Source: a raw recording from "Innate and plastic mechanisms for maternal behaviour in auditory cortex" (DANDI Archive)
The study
Mouse pups away from the nest emit ultrasonic distress calls, and virgin females can learn to retrieve them while co-housed with a mother and litter. The authors imaged calcium in excitatory or inhibitory neurons of the auditory cortex of female mice during tones, recorded pup calls and calls morphed in tempo, to ask how much call sensitivity is innate and how pup experience and oxytocin shape it.

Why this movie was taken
It is one of many recordings in the collection, not chosen for what it shows, and may be uneventful. It shows the left auditory cortex in vivo of a pup-experienced (co-housed) virgin female, C57BL/6, by two-photon imaging of a calcium indicator (not named) in excitatory neurons; a cell brightens as calcium rises with firing. Calls played: j8a (prototypical, i.e. with the most common interval between syllables), j1a and j3a (non-prototypical); sound times are not stored. One grey panel, 232 frames, 0-59.14 s, about 0.26 s apart, excerpted from raw frames 374-607 of 1220. Running mean of 3 frames (0.8 s), light smoothing, fixed contrast, enlarged 1.5-fold; no motion or bleaching correction. Brief events are blurred in time. Scale not recorded; orientation uncertain.

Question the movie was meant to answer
Do excitatory neurons in the auditory cortex of an experienced virgin change their calcium signal while prototypical and non-prototypical pup calls are played, and if so, which cells and when?

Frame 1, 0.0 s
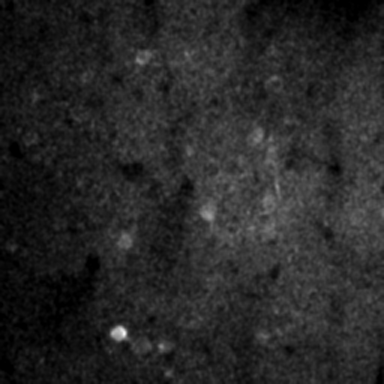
Excitatory neurons of the left auditory cortex lie here in a living, pup-experienced virgin, embedded in a felt of dendrites and axons that gives the diffuse neuropil glow. When sound-driven input makes one of them spike, voltage-gated channels admit calcium, which binds the indicator and brightens the soma; pumps and buffers then clear it over roughly a second or so. In other work, experience with pups lets oxytocin rebalance excitation and inhibition in the left primary auditory cortex and strengthens spiking to pup calls (PMC13321355); how far this extends to calls with altered tempo is part of this study's question. The test is whether particular cells brighten during j8a, j1a or j3a, although without sound times no event can be assigned to a call.

At the outset most of the population looks quiet: only a dozen or so somata stand out faintly from the neuropil, some as rings because the indicator is kept out of the nucleus. A thin process, probably a dendrite, runs between dim cells, and dark unlabelled gaps are probably blood vessels. One round soma far outshines its dim neighbours. It may be firing, but its evenly filled, nucleus-included look also fits heavy indicator expression or poor health; a single frame cannot separate these, whereas a later fall in its signal would favour activity.

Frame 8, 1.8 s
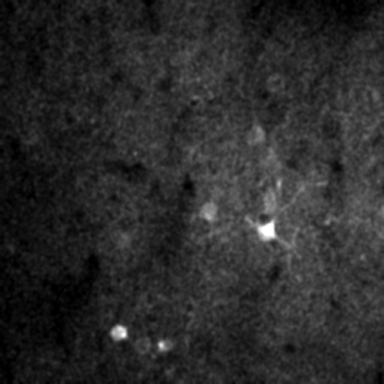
One excitatory neuron, angular in outline, probably fires a burst and loads with calcium. Its soma is only a faint trace at 1.0 s, brightens abruptly by 1.3 s and nears the display ceiling by 1.8 s, with several dendrites lit. Action potentials spreading back into the dendrites would open calcium channels there too, and averaging over 0.8 s would turn an abrupt onset into this ramp.

Another source acts first. Beyond the oval neuron, a dim elongated body and the straight process below it, probably parts of one cell, brighten together, peak near 0.8–1.0 s and fade as the angular neuron rises. The bright round soma is not fixed either: it rises slightly, dips by about a quarter to 1.3 s and climbs again by 1.8 s, which begins to favour activity over static labelling.

A small depth shift remains possible, since the distant ring-shaped soma fades over the same interval. The dark round body beside the angular neuron is weaker evidence, as it hardly changes itself and shows mainly because its neighbour brightens, while the vessels keep their shape. In other work, shifts of a few micrometres change somata relatively little but small structures much more (PMC7318612), so the somatic rise is the more trustworthy signal.

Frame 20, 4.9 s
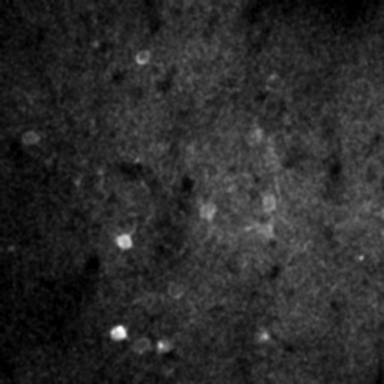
The angular neuron unloads its calcium: it stays bright to 2.3 s, dims by 2.8 s, drops sharply by 3.3 s and is faint by 4.9 s. Pumping calcium out after a burst would give such a fall over about a second, and the central soma just across from it holds nearly steady, as the firing account predicted. Thin processes around it light briefly between about 1.8 and 3 s, and a straight one leads from the soma at 3.3 s. Calcium in dendrites could do this, though thin processes are also the structures most sensitive to a small change of depth.

The angular cell did not act alone. The round soma regains near-ceiling brightness by 2.0 s and holds it, its small neighbour climbs to a peak near 2.6 s, and the neuropil brightens around 2.0 s, so several cells probably shared input.

A second neuron, across the dark gap from the central cell and barely visible at 1.8 s, appears by 3.3 s and brightens clearly between 4.4 and 4.9 s, as does the distant ring-shaped soma. With many neighbours little changed, this later rise suggests firing in selected cells. No call can be assigned.

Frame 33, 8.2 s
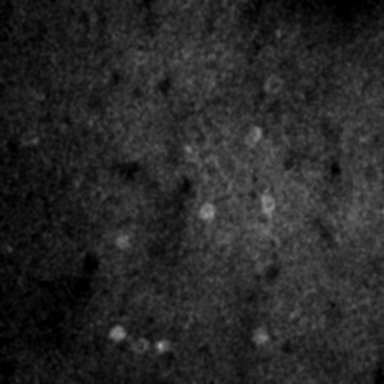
The gap-side neuron reaches its peak near 5.4 s and then unloads its calcium: it is still bright at 5.9 s, drops markedly by 6.7 s and is faint from 7.2 s. The distant ring-shaped soma peaks with it, near 5.6 s, and is almost lost by 8.2 s. Small fragments beside a dark vessel, probably pieces of dendrite or axon, flash at 5.4 s and fade by 6 s. Pumping out calcium after a few spikes would give such decays, and shared input could explain the pairing.

The long-bright round soma dims by about half to a moderate level. This fits its earlier dip and weakens the idea of fixed heavy labelling, because the dim ring-shaped cell beside it stays steady.

The small soma near that ring falls to a low point by 6.9 s, rebounds at 7.7 s to more than twice that level and eases again, while its closest neighbours change little. Such a brief, local rise suggests spiking, though not which call, if any, drove it. Fine processes come and go, so a small change of depth cannot be excluded, but these somatic changes do not need one.

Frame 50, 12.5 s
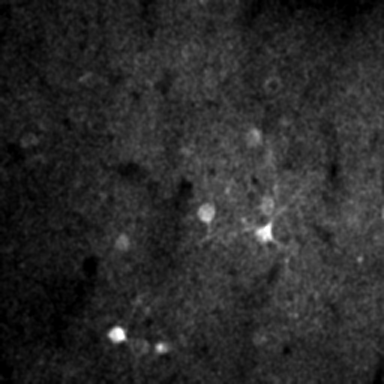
The long-bright neuron reloads with calcium, and the angular neuron then fires a second probable burst. The long-bright soma dims to 9.2 s, climbs steeply by 10.2 s and is very bright by 10.8–11.0 s, while the ring-shaped cell beside it stays faint. A plane shift alone would hardly do that, so my early suspicion of fixed heavy labelling or poor health now looks unlikely. The gap-side neuron rises with it, peaks near 11.0 s and clears, whereas the long-bright soma dips only a little and holds its calcium to 12.5 s, as sustained firing would.

The angular neuron, nearly invisible since its burst at 1.8 s, is a faint trace at 11.8 s and brightly lit by 12.5 s, with radiating dendrites as before. Its repeat at the same place and in the same shape is what renewed spiking would produce. The small soma rebounds from 11.8 s, and the central soma starts to brighten at 12.5 s, so several cells are joining.

Straight processes around the angular neuron flash at 10.2–10.8 s without its soma. They include the one below the elongated body that lit at 0.8 s, so they probably belong to another cell. Shared input is plausible, but no call can be assigned.

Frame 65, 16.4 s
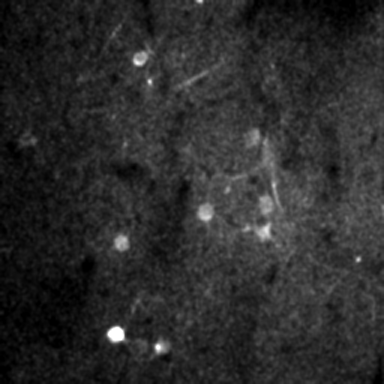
The central and angular neurons load with calcium almost together. The central soma climbs from 12.3 s, peaks near 13.0 s with its tapering dendrite lit, and falls by half within about 0.8 s, as a short burst invading the dendrite and then cleared by pumps would produce. The angular neuron reaches the display ceiling by 13.3 s, then falls through 14.3 s to a moderate level by 15.1 s. The neuropil brightens at about 12.8 s too, so shared input to many fibres is likely.

A different pair follows. The distant ring-shaped soma, quiet since about 8 s, lights strongly between 14.3 and 15.1 s as the gap-side neuron brightens again, repeating their joint rise near 5 s. The small soma recovers over the same second while the central cell stays near its post-burst level, so recruitment is selective.

Long straight processes, probably dendrites, emerge by 15.9–16.4 s near the angular neuron and by 16.4 s near the ring. The first include the elongated body and process seen at 0.8 s. They may belong to active cells outside the plane, but unlabelled structure around the ring also matches less well here, so a small depth shift is possible. The long-bright soma stays near the display ceiling, hiding any further rise.

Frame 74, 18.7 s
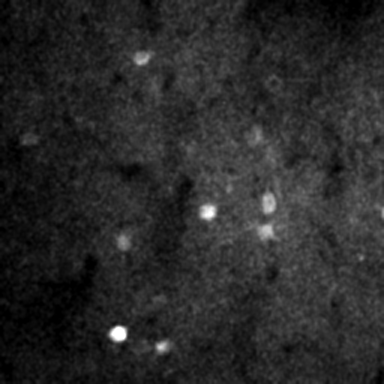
The central neuron fires a second probable burst, heavier than the one at 13.0 s. Its soma was already in focus at moderate brightness. It jumps from 16.4 s, is very bright by 16.9 s and sits at the display ceiling from 17.2 to 17.7 s, then eases and is clearly dimmer by 18.7 s, though still above its starting level. The tapering process, probably a dendrite, lights up from the soma and fades with it, as expected if spikes spread into it and pumps then clear the calcium.

Other cells join within half a second. The gap-side neuron reaches one of its strongest peaks near 17.2 s, the distant ring-shaped soma has a second peak near 16.9 s, and the neuropil brightens around 16.9 s, so common input probably recruits them. A compact spot and an oblique process beside that ring also light at 16.9 s and fade by 18 s in fixed places.

Unlabelled structure near the ring matches less well around 16–17 s, so a small change of depth could strengthen the thin processes there. The angular neuron dims to 17.9 s, then starts back, while the oval ring beside it brightens by 18.4 s, as firing or better focus would do. The long-bright soma remains near the ceiling. No call can be assigned.

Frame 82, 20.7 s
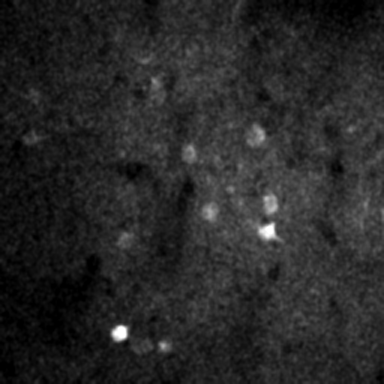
The central neuron continues to clear its calcium while the angular neuron probably starts another bout of firing. The central soma dims steadily from 18.7 s to near its resting level by 20.7 s, about three seconds after its peak. Its signal halves in about 1.8 s after leaving the ceiling, more slowly than after the burst at 13.0 s, so trailing spikes or a larger load to clear may prolong it. The angular soma climbs through 19.7 s to near the display ceiling by 20.5 s, with a short dendritic stub, while the oval ring beside it stays bright. So gradual a rise suggests repeated spikes.

Two somata beyond the central cell join in. One bordering the dark gap is flat to 19.2 s and bright by 19.7–20.0 s; the other, beyond the oval neuron, rises between 19.7 and 20.5 s. Neuropil brightens at 20.2 s, so the new activity is probably shared. The spot and oblique process beside the distant ring relight weakly around 20.0 s, where they lay at 16.9 s.

The distant ring meanwhile clears, fading to a thin crescent by 20.5 s. Depth may still contribute to such shapes, but the new rises are quick enough for firing. The long-bright soma stays near the ceiling. No call can be assigned.

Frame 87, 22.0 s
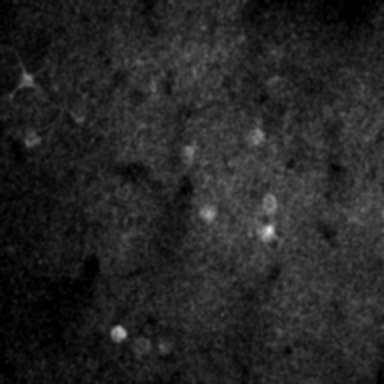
Much of the active group probably falls quiet together. The angular and long-bright somata leave the display ceiling and dim steadily from about 21 s, the small soma and the gap-side neuron fade with them, and the neuropil loses about a tenth of its signal by the end of the interval. Slackening input, followed by pumping, would lower calcium in all of these at once. The dim ring-shaped cells nearby do not fade, which argues against a general loss of focus or brightness. The oval neuron thins to a ring around its dark nucleus, as expected when the calcium signal in its cytoplasm drops. The central neuron changes little, so its slow clearance has largely levelled off.

Far from these cells a star-shaped neuron with radiating dendrites does the opposite. It is invisible until 21.2 s, appears by 21.5 s and is brightest at 22.0 s. A burst invading its dendrites would rise this fast, but a curved process also sharpens nearby and local unlabelled structure matches a little less well, so movement into focus may contribute. No call can be assigned.

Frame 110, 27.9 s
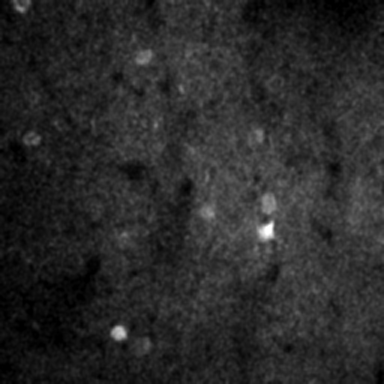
The angular and long-bright neurons probably stop firing and then start again together. Both dim to a low point around 24–25 s, then climb steeply by 25.9 s, while the central neuron between them changes little. The long-bright soma keeps its size and outline throughout, so its calcium is probably changing; it nears the ceiling at 26.4 s and eases by 27.9 s while the angular cell stays very bright. A dendrite lights beside the angular soma at 25.9 s and others radiate at 26.9 s, as spikes invading them would produce. Shared input could link the pair, and the neuropil, at its lowest from 22 to 25 s, recovers as they rise.

The star-shaped neuron fades gradually rather than vanishing: its soma is about half as bright by 23.0 s and lost near 24 s, after its dendrites. That course fits calcium clearance, although focus is not excluded.

The gap-side neuron shows a small, short rise near 25.6 s, the distant ring-shaped soma brightens from about 26.5 s, and the oval neuron fills in by 27.9 s as new somata appear at the field's edge. These later gains could be firing or focus. No call can be assigned.

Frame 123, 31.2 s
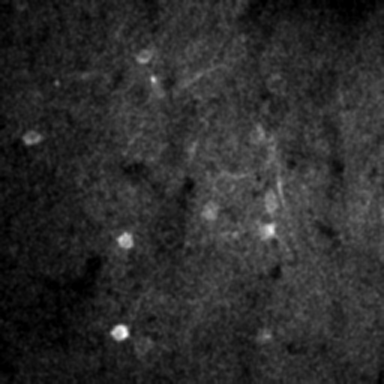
The angular and long-bright neurons now part company, so their last joint rise need not mean a lasting shared drive. The long-bright soma unloads calcium through 28.9 s to a low at 30.2 s, while the angular soma dips at 28.7 s, refills to the display ceiling with its dendrites lit by 29.4–29.7 s, then declines through 31.2 s.

Thin processes give a new event. Two short spindle-shaped profiles near the distant ring, probably dendrites or axons cut obliquely, light together from 28.2 s, peak near 28.7 s and are gone by 29.7 s. They stay in place and unlabelled structure around them holds, so a brief calcium rise is more likely than passage through focus. The spot and oblique process known from 16.9 s then light by 30.2 s.

A group of somata follows. The gap-side neuron, hardly visible until 30.2 s, appears as a ring at 30.7 s and is strongly lit by 31.2 s; the distant ring, lost by 29.7 s, returns with it, and the long-bright soma jumps to twice its signal. The neuropil brightens too. Near-simultaneous spiking from common input, possibly a call, would explain this. No call can be assigned.

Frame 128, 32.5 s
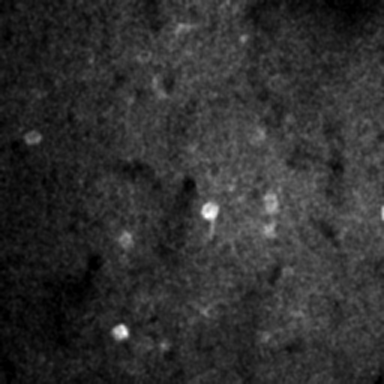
The central neuron probably fires a third burst. Its soma is moderate and slightly more ring-like at 32.0–32.3 s, then jumps toward the display ceiling by 32.5 s while its tapering dendrite lights with it, much as at 13.0 and 16.9 s. Spikes invading that dendrite explain the pairing, and the angular neighbour does not jump, which argues against a simple plane shift. A soma at the field's edge jumps in the same quarter-second, and the neuropil brightens steeply across the field between 32.0 and 32.5 s. So many fibres are probably active at once, and shared input, possibly a call, could recruit both cells.

The earlier group is meanwhile falling quiet. The gap-side neuron dims from 31.5 s to a fainter level, as expected when pumps clear calcium after a short burst, the distant ring-shaped soma fades with it, and the angular neuron keeps declining, whereas the long-bright soma eases only slightly. The long processes fade over the same second; the field also slides sideways slightly around 31–32 s, so a small shift could contribute to that, although unlabelled structure stays well matched. No call can be assigned.

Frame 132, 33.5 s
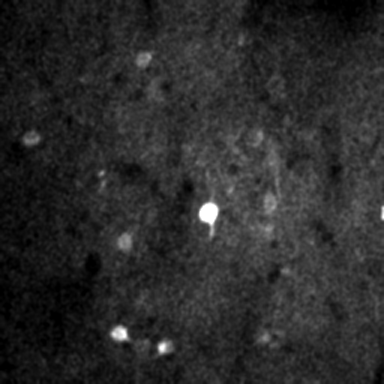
The central neuron's third burst grows into the strongest calcium load it has shown, within the strongest field-wide surge so far. Its soma is fully at the display ceiling by 32.8 s and holds there, so its true peak is hidden. The tapering dendrite brightens with it and can be traced farthest around 32.8–33.0 s, as repeated spikes invading it would produce. By 33.5 s the lit stretch is shorter, since thin dendrites can clear calcium faster than a soma, though a faint process on the soma's opposite side leaves a small tilt or depth shift possible.

Other cells join within half a second. The edge soma peaks at 32.8–33.0 s and falls by 33.5 s; the oval neuron brightens around 32.8 s; the small soma starts at 32.5 s and climbs to very bright; and the long-bright soma rises to near the ceiling by 33.0–33.3 s. The neuropil is at its brightest at 32.5–32.8 s. Such close timing suggests shared input, possibly a call, while spontaneous population activity would look the same.

The surge is not universal, because the angular neuron keeps fading. As it ends, the distant ring-shaped soma and the gap-side neuron start to brighten again, and fragments beside a dark vessel light at 33.5 s.

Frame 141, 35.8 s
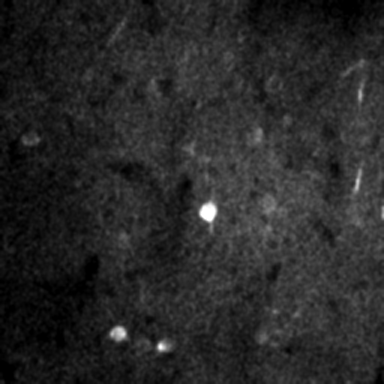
The central neuron is holding a heavy calcium load rather than starting a new burst. Its soma remains at the display ceiling from 32.8 s to 35.8 s, far longer than in its earlier bursts, so continued spiking is likely, although a very large load clearing slowly would look the same. The bright core shrinks slightly by 34.3 s, hinting that calcium is already falling behind that ceiling. The dendrite shortens to a thin stub, as expected if it clears faster than the soma.

Other neurons complete a brief joint event. The gap-side neuron and the distant ring-shaped soma peak together near 33.8 s, with fragments beside a dark vessel flashing at the same moment, and all fade by 34.8 s. Shared input would explain a pair that has now risen together several times. The long-bright soma drops by 34.0 s and partly recovers by 35.6 s; its small neighbour dips only modestly.

Straight processes, probably dendrites or axons, light far off at 35.3–35.8 s without a visible parent soma. They brighten in place while unlabelled structure around them keeps its shape, so calcium in fibres whose somata lie outside the plane is at least as likely as drift. No call can be assigned.

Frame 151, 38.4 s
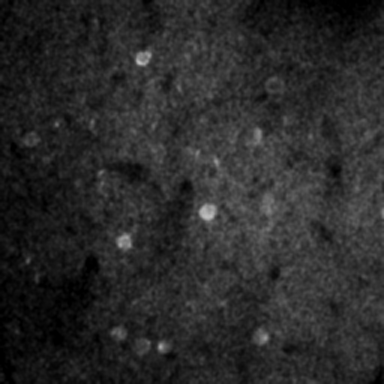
The central neuron is finally unloading calcium after its long third burst. Its soma leaves the display ceiling between 35.8 and 36.6 s, shows a slightly darker centre by 37.1–37.6 s, consistent with the indicator being excluded from the nucleus, then dims slowly to a still-bright level. Its signal halves in about 1.5 s, so once the load starts to fall, clearance is no slower than after its burst near 17 s. The steady outline favours falling calcium, as spiking slackens and pumps catch up. The long-bright soma and its small neighbour decline too, so several cells are probably quieting together.

Others then gain signal. Between 37.1 and 37.6 s the gap-side neuron and the distant ring-shaped soma light up together, and both strengthen by 38.4 s; another, beyond the small neighbour, rises more gradually. This pair also rose near 5, 15–17, 31 and 34 s, so shared input is becoming the better explanation, though a recurring depth shift would couple cells too. The far straight processes fade between 36.4 and 37.4 s, over about a second as calcium would, and a different one flickers through at 37.4–37.9 s. No call can be assigned.

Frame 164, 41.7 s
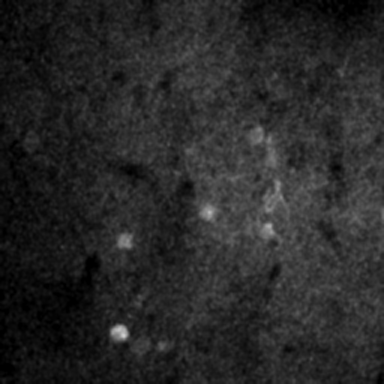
The gap-side neuron and the distant ring-shaped soma complete a short bout of probable firing. Both peak near 38.7–38.9 s, with the fragments beside a dark vessel, and both fall through 39.4 s, as pumping calcium out would produce. They then separate: the gap-side neuron, dim at 40.4 s, recovers partly by 41.2 s while the ring stays lost. Common input fits the first event, but it does not bind the two cells every time.

The long-bright neuron reloads calcium, climbing from 40.7 s to strongly lit by 41.7 s while its ring-shaped neighbour stays faint and the small one dims. That selective rise favours renewed spiking. The central neuron's clearance is interrupted by a small rebound at 40.7 s, after which its bright core becomes more compact by 41.7 s, perhaps because the plane is tilting slightly.

From 40.7 s a connected set of thin processes lights up: the elongated body beyond the oval neuron, the straight process below it and two thin branches. The body and straight process peak near 41.2–41.5 s, at the sites lit at 0.8, 16.4 and 31.2 s, so calcium in one recurring arbor is likely. By 41.7 s the branches fade as the angular neuron's soma relights modestly. No call can be assigned.

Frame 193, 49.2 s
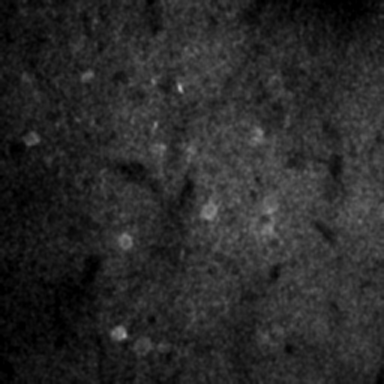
Probable firing moves through a sequence of separate neurons rather than one shared burst. The soma bordering the dark gap, near the central cell, goes from barely visible at 42.2 s to strongly lit by 43.0 s and is dim again by 44.3 s. By then the neuron beyond the oval cell lights as a sharp ring around its dark nucleus, then falls by 45.6 s. These two also rose in close succession at 19.5–20.5 s. The angular neuron brightens weakly at 42.0 and 44.5 s and more strongly at 47.6 s, fading by 48.6 s, so it has kept firing at a lower level. A small soma far off flashes near 47.4 s and is gone by 48.6 s, when the star-shaped neuron reappears.

The long-bright neuron peaks at 42.2 s, unloads to a faint level by 46.6 s, then partly recovers by 48.9 s. Its slightly darker centre at 47.9 s further weakens my early suspicion of a nucleus-filled, unhealthy cell. At 49.2 s the two spindle-shaped processes from 28.7 s light again, more weakly, in the same places.

Drift is real here. The field slides sideways and the central neuron narrows to an off-centre spot through about 42–45 s before looking whole again, so some of the ring-like shapes are probably focus. No call can be assigned.

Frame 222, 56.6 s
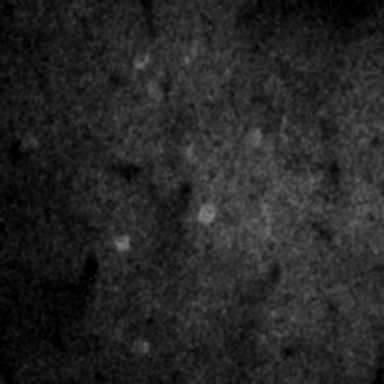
The gap-side neuron probably fires twice, while the long-bright neuron falls quiet. The gap-side soma brightens by 49.4–50.9 s, dims through 52.5 s, then climbs again from 53.5 s to its strongest level of this interval at 55.3 s, its dark centre filling in, before fading by 56.6 s. Spikes admitting calcium, followed by pumping, would produce these cycles. The central neuron stays moderate and often ring-like, which argues against a uniform change in signal. The long-bright soma is already faint by 50.4 s and nearly lost by 52.5 s while the dim ring beside it stays visible, so clearance is more likely than loss of focus.

The distant ring-shaped soma stays silent through the first rise but joins the second, emerging by 54.0 s and dimming by 56.6 s. A recurring depth shift should bring both back each time, so this partial pairing fits input that sometimes reaches both cells.

The spot and oblique process beside the ring light at 49.9 s, without the ring, and again at 54.3 s, with it, always in the same places. They are therefore probably another cell's dendrites, with brief calcium rises of about a second. By 56.6 s the neuropil has dimmed too, as expected if overall activity ebbs. No call can be assigned.

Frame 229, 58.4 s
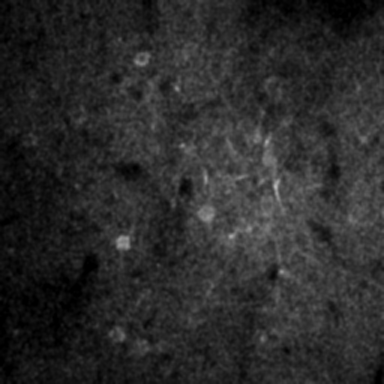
A field-wide return of calcium probably explains this interval, after the lull around 57 s. Between 57.6 and 58.4 s the neuropil regains about a tenth of its signal, and a set of short, differently angled processes, probably dendrites, lights up beside the central neuron with a dim elongated body in line with the brightest of them. The body and that process are the ones that rose at 0.8, 16.4, 31.2 and 41.2 s. A burst could invade a dendritic tree this fast, and the body's weaker signal suggests that the main soma may lie outside the plane.

The gap-side neuron and the distant ring-shaped soma fade by 57.3 s, then return together by 58.4 s, the ring sharply outlined around its nucleus. Near-simultaneous spiking from common input would do this, along with the neuropil. The dark unlabelled bodies near the ring and the faint ring farther off have been there all along, so they give no sign of a new depth. A small shift could still strengthen the thinnest processes. The central neuron barely changes, so it shows no new burst. No call can be assigned.

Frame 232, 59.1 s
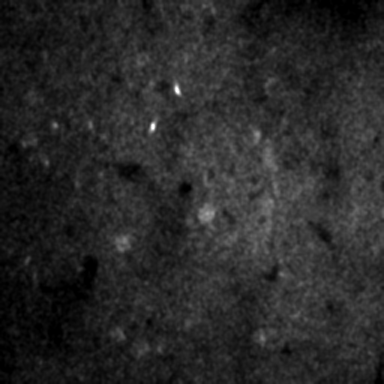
Two thin processes probably load with calcium together as the recording ends. These spindle-shaped profiles, likely dendrites or axons crossing the plane obliquely, are little more than specks at 58.4 s, brighten by 58.6 s and are near the display ceiling by 58.9 s, with no soma attached. The same two lit together at 28.7 s and more weakly near 49.2 s. They brighten without moving along their length, and unlabelled structure around them is little changed, so a burst in one parent cell, or in two cells sharing input, explains them better than a new depth. In other work, calcium transients in layer 5 dendritic tufts are widespread and strongly coupled to trunk and soma (PMC6974354), so the active soma may simply lie outside the plane. A small shift remains possible because thin processes are so sensitive to it.

Other calcium signals ebb over the same half-second. The processes beside the central neuron fade, the distant ring dims, and the gap-side neuron falls back, as the neuropil passes its brief peak. So activity seems to pass from one set of fibres to another.

The central neuron stays moderate, with no new burst. Its earlier three bursts remain the strongest evidence for selective firing, but without sound times none can be tied to a call.

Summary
Excitatory auditory cortical neurons admit calcium through voltage-gated channels when they spike, then pump it out, so each soma's brightness is a blurred record of its firing. Activity here was sparse in single cells but often loosely shared. The central neuron gave the clearest events: three probable bursts, near 13.0, 16.9 and 32.5 s, each with its dendrite lit; the third held the display ceiling from 32.8 to 35.8 s. The angular neuron rose strongly near 1.8, 13, 20.5, 27.6 and 29.5 s and weakly near 42, 44.5 and 47.6 s. The long-bright soma rose and fell many times and was faint at the end, so its calcium was not fixed. The gap-side neuron and the distant ring-shaped neuron rose together near 5.5, 15–17, 31, 34, 38.8, 55 and 58.4 s, though not at 50.5 s.

The neuropil brightened in brief surges, the largest at 32.5–32.8 s and lesser ones near 2, 17, 31, 38.7 and 58.5 s. The long-bright, oval, gap-side and ring-shaped neurons tended to rise with these surges, whereas dim reference rings did not rise above their surroundings. This suggests population-wide input rather than a change in illumination. The field slid sideways slightly and the plane probably tilted around 42–45 s, but vessels and unlabelled gaps stayed recognisable throughout. Most somatic rises therefore do not need a depth change, although shifts of a few micrometres cannot be excluded and matter most for thin processes.

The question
Partly. Some excitatory neurons very probably changed calcium: the central one at 13.0, 16.9 and 32.5 s, the long-bright and angular ones repeatedly, and the gap-side and ring-shaped pair. The single bouts of the star-shaped and far-off somata are weaker evidence.

Whether calls caused any change is not answered. Without sound times, no event can be assigned to j8a, j1a or j3a or separated from spontaneous firing. Neuropil surges also occur in recordings of this same field during prototypical or pitch-shifted calls, so they are not peculiar to this set, and no naive animal is shown.

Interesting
1. At 32.5 s the central, edge and small somata begin to rise within about a quarter-second, the long-bright soma by 32.8 s, as the neuropil surges, while the angular neuron keeps fading. This could be a call-driven volley or a spontaneous population event. I am confident of the timing, not the cause. Repeating the calls with logged onset times would decide.

2. Thin processes light for about a second in fixed places: two spindle-shaped ones at 28.7, 49.3 and 59 s, a spot with an oblique process near 17, 20, 30, 50 and 54 s, and an elongated body with a straight process near 1, 16, 31, 41 and 58 s. Calcium in dendrites or axons of cells outside the plane is likely, with moderate confidence. Fast volumetric imaging with a calcium-insensitive label would separate this from focus.

3. The central neuron held calcium for seconds in its third burst, yet once the signal left the ceiling it halved in about 1.5 s, no slower than after the second (about 1.8 s). This favours prolonged firing over unusually slow clearance, but the clipped peak could mislead. Simultaneous cell-attached recording, with the display ceiling removed, would decide.

